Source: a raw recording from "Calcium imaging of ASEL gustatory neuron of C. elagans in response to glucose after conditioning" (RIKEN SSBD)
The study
Adult worms expressing the FRET calcium indicator YC2.60 in the taste neuron ASEL were fed overnight on NaCl-free plates with 100 mM glucose (conditioned) or without it (naive), then held in a microfluidic device while glucose at the nose was stepped down and back up.

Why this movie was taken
It is one of many single-worm recordings made to compare naive wild type, conditioned wild type and conditioned unc-13(e51), a mutant defective in synaptic transmission. This worm is conditioned unc-13(e51). Three panels show the same head: CFP (left), YFP (middle), YFP/CFP ratio (right; blue 1.5 or less to red 3.8 or more, higher meaning more calcium; brightness follows total fluorescence). There are 241 frames, about 0.55 s apart, 0 to about 132 s; 0.4 µm per pixel. Glucose is 15 mM, drops to 0 mM at about frame 101 (55 s) and returns to 15 mM at about frame 201 (110 s); switch frames are inferred from the protocol. Images are background-subtracted and smoothed, without motion, bleaching or bleed-through correction. Colour at dim edges or in autofluorescent tissue is not a calcium readout; movement and focus also change brightness.

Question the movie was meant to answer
Does the YFP/CFP ratio in ASEL change when glucose is removed or returned in a conditioned unc-13 mutant, and if so when and in which direction?

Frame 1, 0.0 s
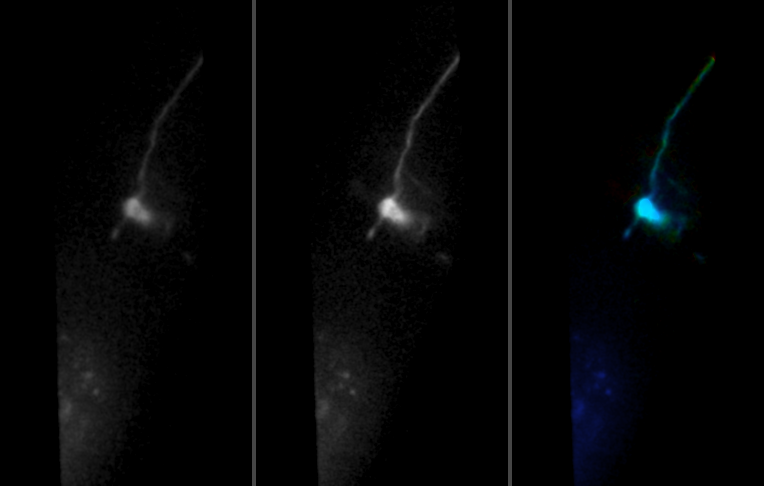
ASEL is one of the worm's paired amphid taste neurons. Its dendrite runs from the soma toward the nose tip, where a cilium samples the surroundings, and its axon joins the nerve ring, the head's main synaptic neuropil. In other work, ASEL is excited by rising NaCl: ciliary cGMP signalling opens TAX-2/TAX-4 channels, and depolarisation lets calcium into the cell [PMC6401061]. In YC2.60, calcium-bound calmodulin folds onto its M13 peptide, increasing energy transfer from CFP to YFP and raising the ratio.

The experiment asks whether glucose steps change calcium in ASEL after overnight glucose without salt. UNC-13 primes synaptic vesicles, so its loss strongly reduces fast chemical transmission. A surviving response would favour sensing within ASEL, although neuropeptides or gap junctions could still contribute.

Now, in steady 15 mM glucose, the soma holds a low to moderate ratio, roughly 2, so calcium appears to be near a resting level, although one frame cannot establish a stable baseline. The dendrite can be followed for about 60 µm before it leaves the imaged area, so the nose tip and sensory cilium are not in view. A short process leaving the soma's other side is probably the start of the axon. The higher ratio along the thin distal dendrite is unreliable in such dim signal. The low-ratio spots farther back are probably gut autofluorescence, not calcium.

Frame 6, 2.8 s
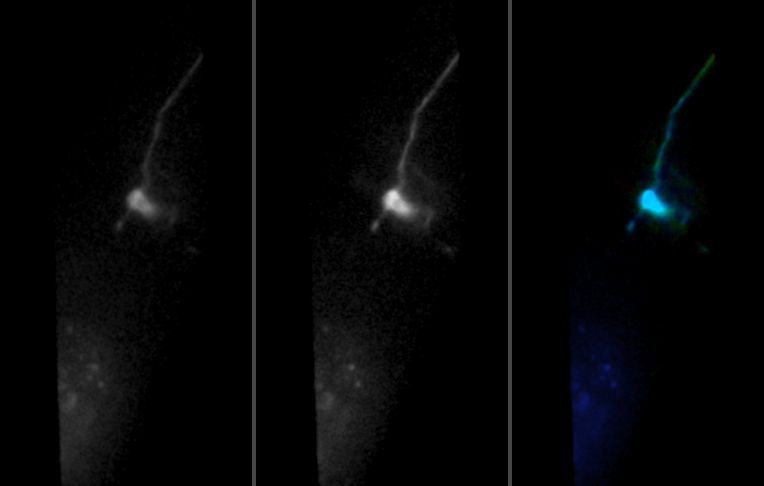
ASEL stays at its resting level under constant 15 mM glucose. The soma's ratio remains near 2, with only small flicker between neighbouring frames, so nothing here suggests a spontaneous calcium transient. This begins to establish the baseline against which glucose removal will be judged, although three seconds is too short to rule out slow drift.

The worm's head, however, slides slightly toward the nose, by about 3.5 µm and fastest at the end. The soma, the bend midway along the dendrite and the gut granules all advance by similar distances, so the tissue in view travels almost as one piece and the dendrite shows no sign of being compressed. Because the nose is out of view, its own movement cannot be judged. Weak body-wall muscle contraction farther back could push the head along its channel, since unc-13 mutants are severely uncoordinated but not always motionless; a small pressure change in the device could too. Because the soma's ratio does not follow the movement, I see no link to ASEL activity. The patchy ratio along the thin dendrite is still too dim to interpret.

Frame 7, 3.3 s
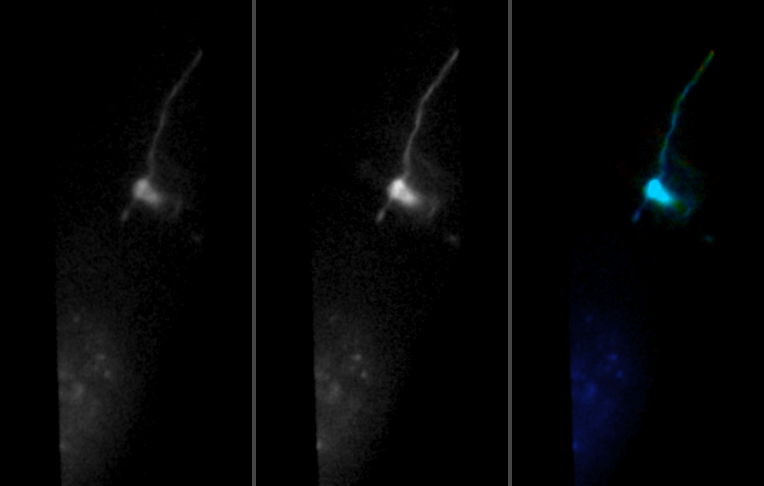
ASEL still shows no calcium response in constant 15 mM glucose. Its soma stays near a ratio of 2 even as the head tissue is displaced again, which supports a resting baseline and argues against an obvious mechanically triggered transient or a large motion artefact in the soma readout.

The push toward the nose continues and quickens. The soma, the dendrite's midway bend and the gut granules each advance by nearly 5 µm within about half a second, so the visible head slides almost as a rigid unit rather than shortening along the dendrite. The dendrite simply passes farther out of the imaged area, with only a slight change in its curve. Such a shared movement fits a push from farther back better than local shortening of the head; residual body-wall muscle activity and device pressure both remain possible causes.

The higher ratio at the dendrite's visible end and the lower ratio in the short process probably reflect dim signal and changing focus, not local calcium.

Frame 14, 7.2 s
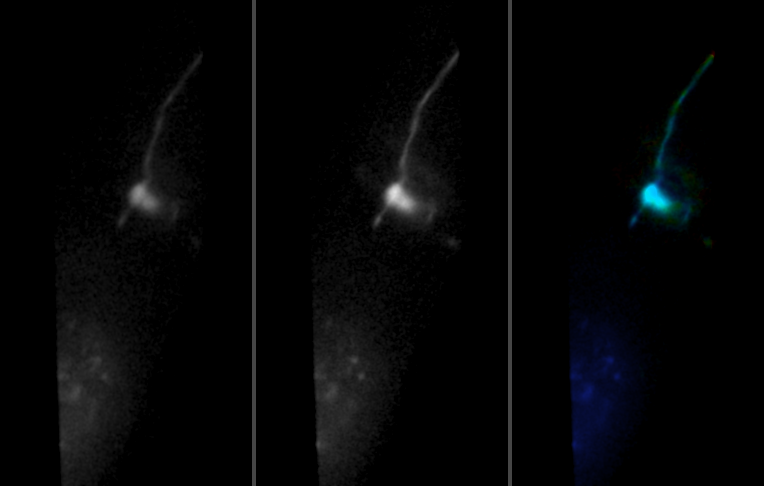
ASEL remains at its resting level in constant 15 mM glucose. The soma's ratio stays near 2 through both the end of the forward push and the reversal that follows, so neither direction of displacement evokes a detectable calcium transient. CFP and YFP in the soma flicker together from frame to frame without a lasting trend, which points to focus rather than calcium.

The head tissue reaches its most forward position at about 4.4 s, then slides back quickly until about 6 s and more slowly afterwards. The soma ends farther from the nose than at 3.3 s, and the dendrite's midway bend retreats with it, so the front of the head still moves as one piece. This fits relaxation of a weak body-wall muscle contraction, or falling device pressure; the seconds-long course is too slow for a single pharyngeal pump. The soma and dendrite retreat somewhat farther than the gut granules, so the tissue between soma and gut deforms a little. Colour shifts along the dendrite still follow dim signal and focus.

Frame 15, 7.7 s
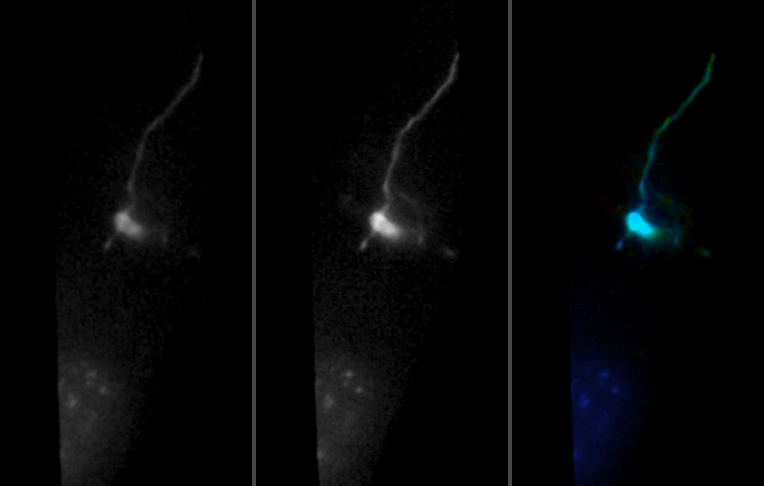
ASEL stays at rest in constant 15 mM glucose while the head is pulled back again. The soma's ratio holds near 2 despite the neuron's largest single-step displacement so far, about 12 µm, so the movement evokes no detectable calcium transient at this sampling rate.

The retreat, which had been slowing, speeds up abruptly within half a second. A renewed jerk fits smooth relaxation less well than I suggested. Body-wall muscle contraction farther back, or a device pressure step, could be pulling the tissue. The soma moves about twice as far as the gut granules and also sideways, so the neck tissue between them is compressed by several micrometres and the head probably bends or rolls as well.

The dendrite's midway bend retreats with the soma. The dendrite itself has therefore not stretched: the retreat draws a more distal stretch, with a further bend, into the imaged area. A faint arc beside the dendrite's base becomes clearer in YFP, possibly ASEL's axon in the nerve ring; its ratio is too dim to read.

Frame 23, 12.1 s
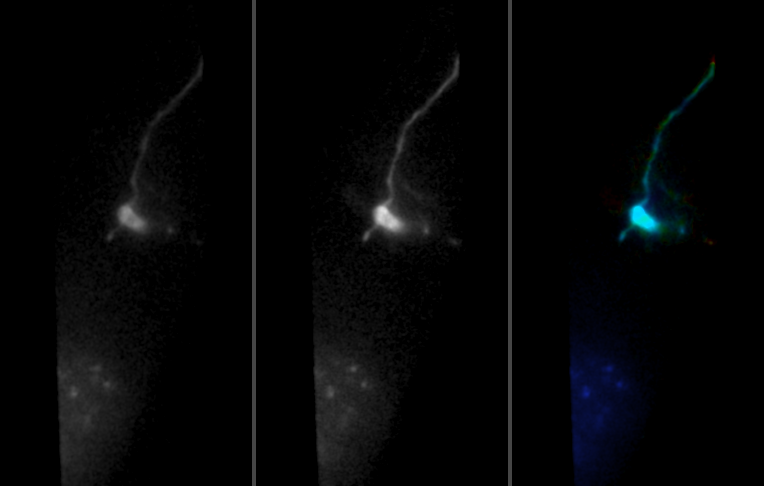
ASEL remains at rest in constant 15 mM glucose. The soma's ratio stays near 2 as the head reverses direction, and its small variations do not exceed frame-to-frame flicker, so there is still no detectable calcium transient and the pre-removal baseline is holding.

The retreat does not continue. The soma and gut granules rebound slightly by 8.2 s, slip back by 9.3 s, then creep steadily toward the nose until 12.1 s. They travel almost equal distances, so this stretch of the head now moves nearly as a unit, unlike the deformation during the last jerk. Elastic recoil, residual body-wall muscle tone or a device pressure change could each explain this.

The dendrite's midway bend advances by the same distance as the soma, so the dendrite is carried along rather than shortened. The hook at its visible end is a more distal bend that is sliding toward the edge of the imaged area. The cilium lies beyond that edge, and the higher ratio at the visible end is not evidence of ciliary calcium.

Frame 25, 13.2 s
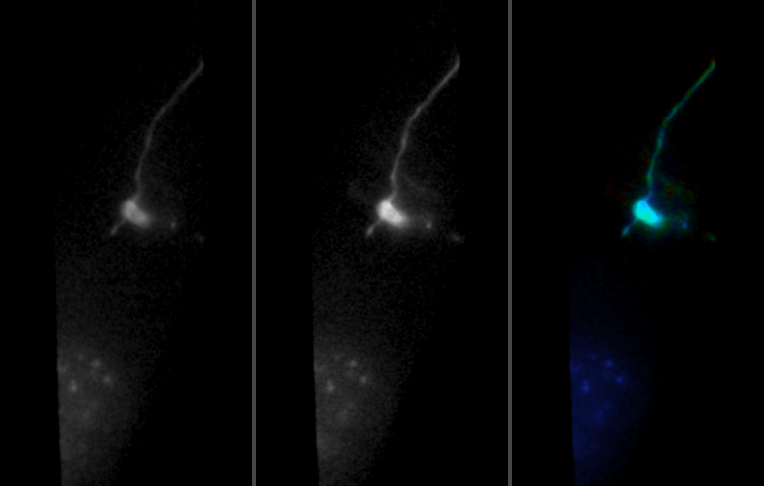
ASEL stays near its resting calcium level in constant 15 mM glucose. The soma's ratio remains about 2.1. A slightly higher ratio on its rear side at 13.2 s is small, appears in one frame during the fastest movement and is not shared by the whole cell body, so it is probably a shift in alignment or focus rather than the start of a calcium transient.

The head keeps moving toward the nose and speeds up in the second half-second. Soma and gut granules again advance by almost equal distances, with the soma also drifting slightly sideways, so this stretch still travels largely as a unit. That fits a push from farther back, by body-wall muscle or device pressure, better than passive recoil dying away.

The dendrite moves with the soma, and its distal bend is now leaving the imaged area, which is why the last visible segment is shorter and the hook less marked. Calcium in the ciliary tip remains out of reach.

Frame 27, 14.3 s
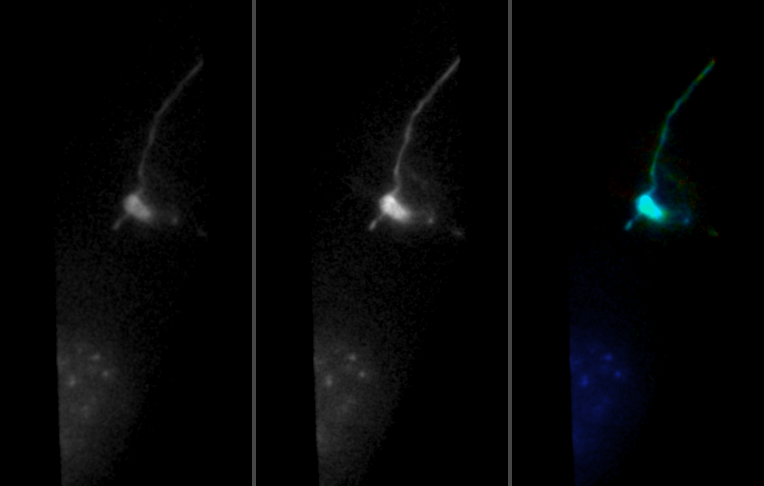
ASEL stays close to rest in constant 15 mM glucose, although the soma's ratio edges up to about 2.15 as the head's forward motion slows. The slightly higher ratio that began on its rear side is now shared by the front half, so it can no longer be dismissed as a purely local alignment error. The rise is only a few per cent, and could be a weak calcium fluctuation or a change of focus as the head slides; it is far too small to read as a response.

The soma and gut granules advance toward the nose by nearly equal distances, with about two thirds of the movement before 13.8 s. This slowing could mean that a body-wall muscle contraction is ending, that tissue resistance is building or that device pressure is settling. It also makes elastic recoil harder to dismiss than I suggested at 13.2 s. The soma drifts slightly sideways while the granules do not follow, so the head probably also bends or rolls a little.

The dendrite loses the small hook at its visible end, because its distal bend has slid beyond the imaged area. Calcium in the sensory cilium, farther out still, remains unreadable.

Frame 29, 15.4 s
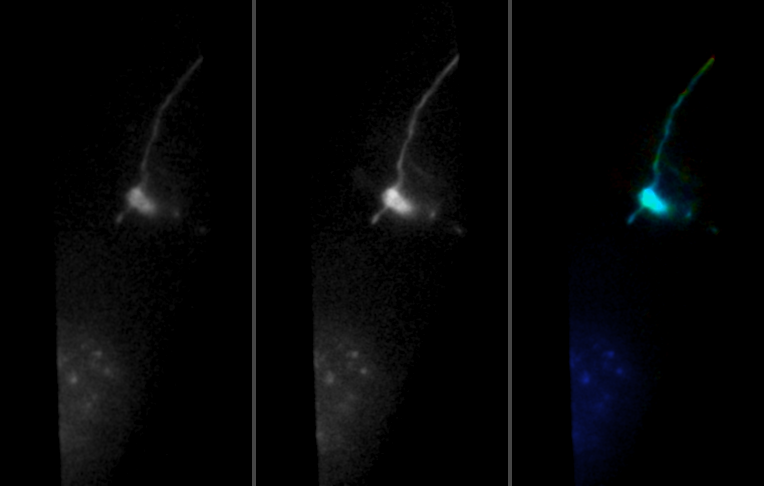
ASEL remains near rest in constant 15 mM glucose. The small, whole-soma rise crests at about 2.17 at 14.8 s and is already easing, to about 2.12, by 15.4 s. A weak, brief calcium rise is possible, but one so small that coincides with the sliding of the head could equally be a focus effect, and the pre-removal baseline still holds.

The head continues toward the nose, faster before 14.8 s than after, when the soma's advance slows but does not stop. The soma and the dendrite's midway bend now advance roughly twice as far as the gut granules, so the neck tissue between soma and gut lengthens instead of travelling as a unit. This region was compressed in the jerk at 7.7 s, so it may be springing back toward its earlier length. Elastic recovery therefore fits at least as well as a fresh push from behind, though muscle activity and device pressure cannot be separated.

The short process and the faint arc beside the dendrite's base look sharper, probably because they have moved into better focus. The arc could be ASEL's axon in the nerve ring, but its ratio remains too dim to interpret.

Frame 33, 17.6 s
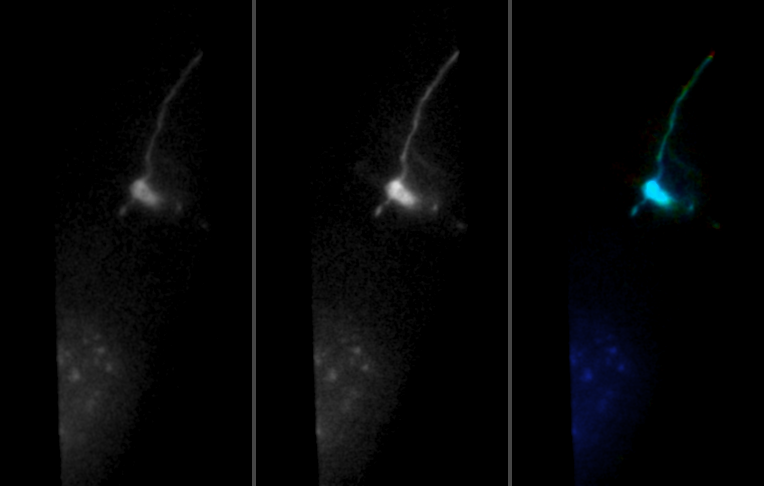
ASEL remains at rest in constant 15 mM glucose. Its soma ratio settles back to about 2.07 by 16.0 s and stays there to 17.6 s, so the small crest at 14.8 s has passed without developing. There is no further upward transient, and the pre-removal baseline still holds.

The soma keeps advancing at a fairly steady pace, about 0.9–1 µm per frame, and also drifts sideways. It moves roughly twice as far as the gut granules, so the tissue between them continues to lengthen. The dendrite's midway bend advances by the same distance as the soma, so there is no shortening along the visible dendrite. A simple push from behind would not readily stretch the neck; elastic recovery of the tissue compressed at 7.7 s, or a pull from in front of the imaged area, fits better, and device pressure remains possible.

The dendrite's visible end shifts because a different part now crosses the edge of the imaged area. Its patchy higher ratio is still too dim to be evidence of dendritic calcium.

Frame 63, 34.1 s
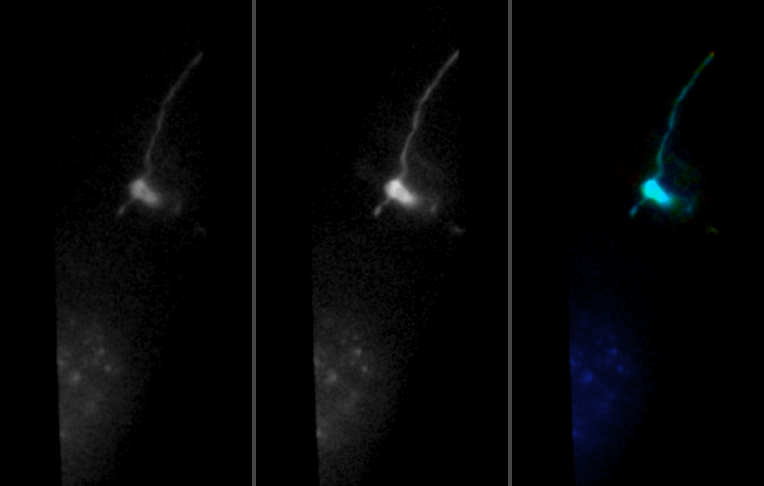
ASEL still gives no clear calcium response in constant 15 mM glucose, but its baseline is less flat than before. The soma's ratio edges up at 20.4 s, falls back by 23.1 s, rises again to perhaps 2.2 around 28.6 s, and returns to about 2 by 34.1 s. Because the change is small and reverses, I treat it as baseline fluctuation. A weak spontaneous calcium fluctuation is possible, since the shift spans most of the cell body, but so is slow focus drift. A change after glucose removal must therefore be larger or more sustained than this to count as a response.

The head has nearly stopped moving, with soma and gut granules only wobbling around their 17.6 s positions, so large displacement cannot explain the ratio change. The earlier muscle contraction or pressure change has apparently settled without pulling the tissue back. The arc and small bright spots beside the soma blur or shift slightly, suggesting a slight residual roll or focus change.

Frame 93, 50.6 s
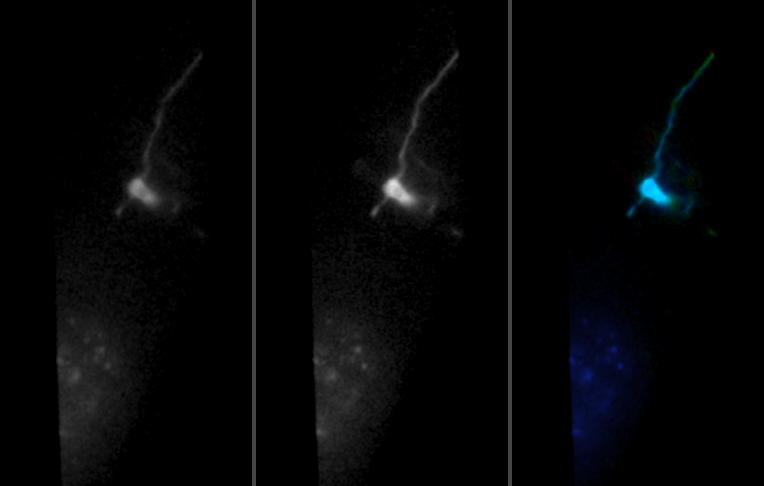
ASEL stays close to its resting calcium level through the last stretch of 15 mM glucose before the inferred switch at 55 s. The soma's ratio dips slightly to about 2.0 at 36.3–38.0 s, recovers to 2.1 by 39.6 s, touches 2.2 at 45.7 s, then eases back to about 2.0 by 49.5–50.6 s. The late decline spans the cell body but is no larger than the earlier dip, so it could be a slight fall in calcium or slow focus drift. Bleaching is a poor explanation, because the ratio has shown no net fall since the start and recovered after the earlier dip. A further slow fall could not simply be credited to removal; a clear rise or an abrupt change of slope would be more convincing.

The head is nearly still. Soma and gut granules shift only slightly, and the dendrite's mid-length bend becomes a little more angular, so any residual muscle activity or pressure change is weak.

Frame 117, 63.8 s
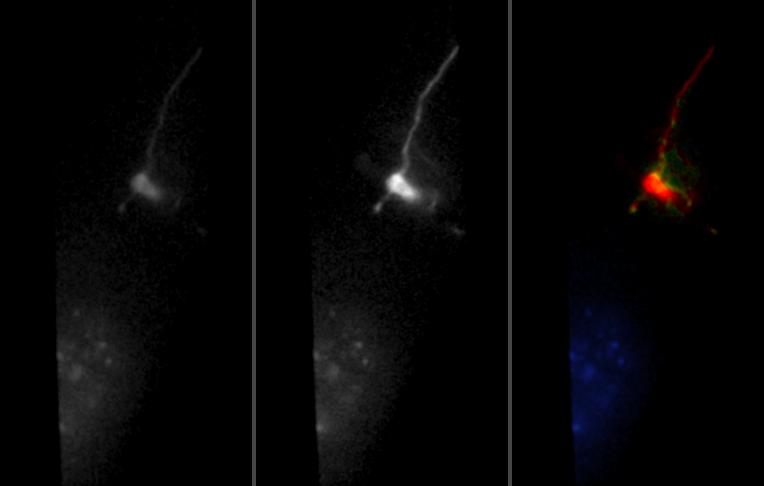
ASEL now mounts a strong calcium rise at the time glucose should be removed, far beyond its earlier baseline wobble. The soma's ratio, back near 2.1 just before, lifts to 2.2 at 55.0 s, reaches 2.8 one frame later and 3.5 by 57.2 s, peaks near 3.8 at 60.0 s, dips to about 3.6 at 62.7 s and is back near 3.7 at 63.8 s. CFP falls by about a third as YFP brightens by a fifth, as expected for increased energy transfer in YC2.60, while the gut keeps its low ratio and the head barely moves during the rise, so bleaching or focus is a poor explanation.

The dendrite and short process rise too. At 55.6 s the distal dendrite has covered about two thirds of its rise and the soma under half, an order that would fit spread from the cilium, but the lead is shorter than one frame. In other work on salt responses, ciliary depolarisation spreads along ASEL's dendrite through EGL-19 L-type calcium channels, which are needed for calcium entry in the soma [PMC6401061]; the same route probably serves here. Because unc-13 loss impairs synaptic input, this supports glucose-decrease sensing within ASEL, although neuropeptides, gap junctions or a flow or osmotic cue at the switch remain possible. The inferred switch time limits latency estimates, and this worm alone cannot show that conditioning created the response.

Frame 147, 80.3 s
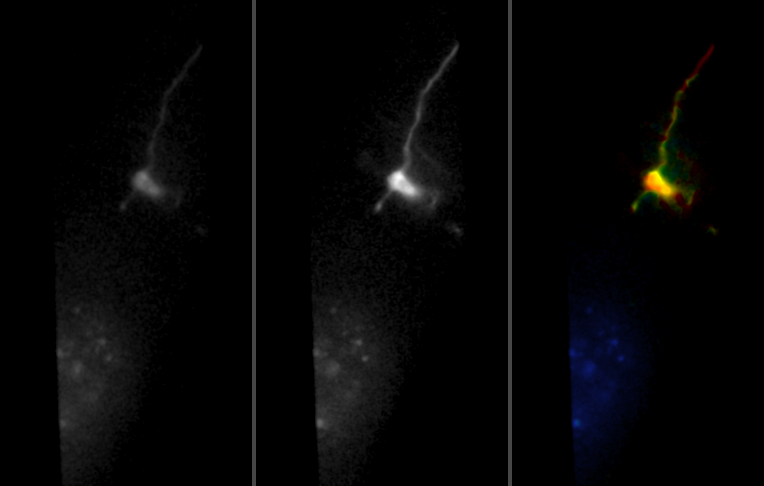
ASEL is partly coming down from its calcium peak while glucose should still be absent, and then holds an elevated level. The soma's ratio falls from about 3.7 at 63.8 s to roughly 3.3 by 72.0 s, then lifts slightly, reaching 3.4–3.5 by 78–79 s, and is about 3.4 at 80.3 s, far above the pre-removal 2. The proximal dendrite, short process and distal dendrite all drop along with the soma. The distal dendrite's ratio stays higher than the soma's, but it did so at rest too, so I would not infer a standing calcium gradient.

With head and gut granules nearly still, movement is a poor explanation; bleaching alone would not produce a fall followed by a slight recovery. Partial adaptation, through reduced ciliary cGMP signalling or calcium-channel inactivation, probably cuts entry until pumps roughly balance it. YC2.60's very high calcium affinity, with a dissociation constant near 40 nM in vitro [PMC4243560], may make the real decline larger than the ratio suggests.

The persistence fits a response to continuing glucose absence better than a brief switching artefact, although sustained flow or osmotic differences remain possible. UNC-13-dependent transmission is probably not essential for maintaining it.

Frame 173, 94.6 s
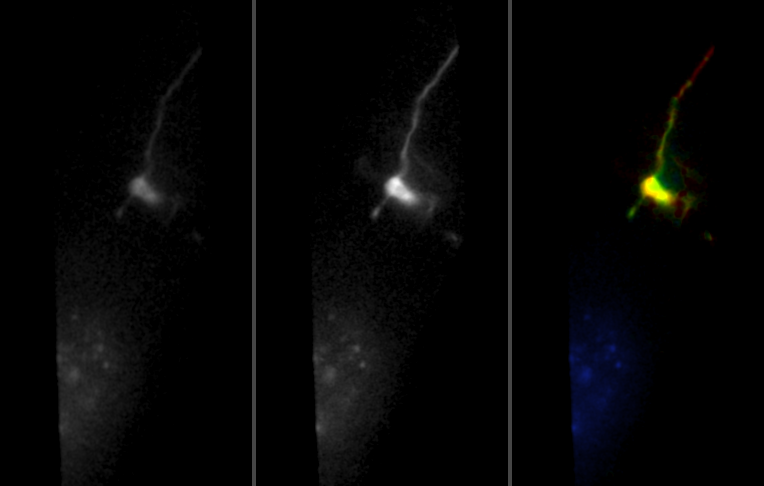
ASEL loses a little more calcium while glucose should still be absent, then stops declining and remains strongly active. The soma's ratio eases from about 3.4 at 80.3 s to 3.2 by 86–88 s, climbs back to almost 3.4 at 91.3 s, drops within a second to about 3.2 and ends there after a smaller upturn at 93.5 s. The dendrite also ends its fall by about 88 s. After about 86 s the cell therefore fluctuates around a raised level instead of adapting further.

The fall at 80–86 s probably reflects further reduction of ciliary drive or calcium-channel inactivation, with pumps slightly outpacing entry, before a new balance is reached. The recovery at 91.3 s argues against bleaching as the main cause. Soma and gut granules drift together slightly away from the nose, but most of the ratio fall comes before much of that drift.

Because the level swings by about 0.2 before the inferred 110 s glucose return, only a clearly larger or more sustained fall then could be attributed to it.

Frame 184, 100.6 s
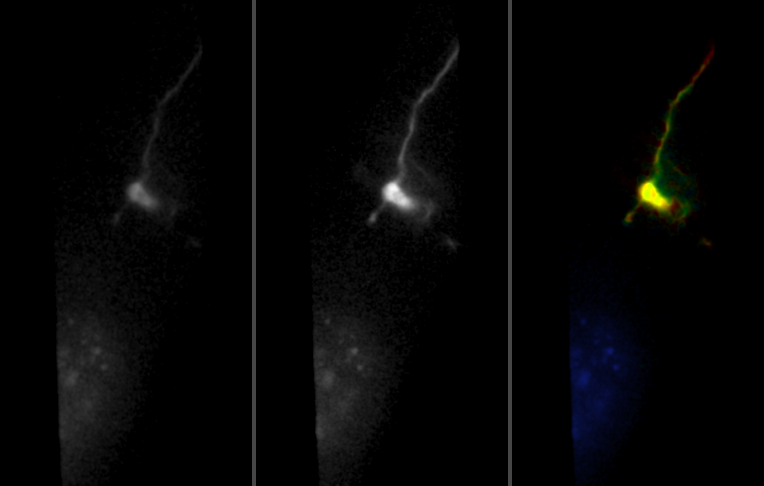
ASEL holds its raised calcium while glucose should still be absent, with small fluctuations and no overall decline. The soma's ratio lifts from about 3.2 at 94.6 s to roughly 3.4 by 96.8 s, stays near that until about 98.5 s, then returns to about 3.2 by 99.5–100.6 s. The lift spans most of the cell body, so calcium entry may briefly have outpaced removal, but it is about as small as the pre-removal wobble and focus could also produce it. I would not call it a second response. The reversal does show that bleaching alone does not set the ratio here.

The head continues to slip away from the nose. The soma moves somewhat farther than the gut granules and the dendrite's mid-length bend sharpens rather than straightening, so the tissue probably bends or rolls slightly. That drift continues while the ratio rises and falls, so displacement alone does not explain the fluctuation. A soma ratio of about 3.2–3.3 is the reference for judging the expected glucose return.

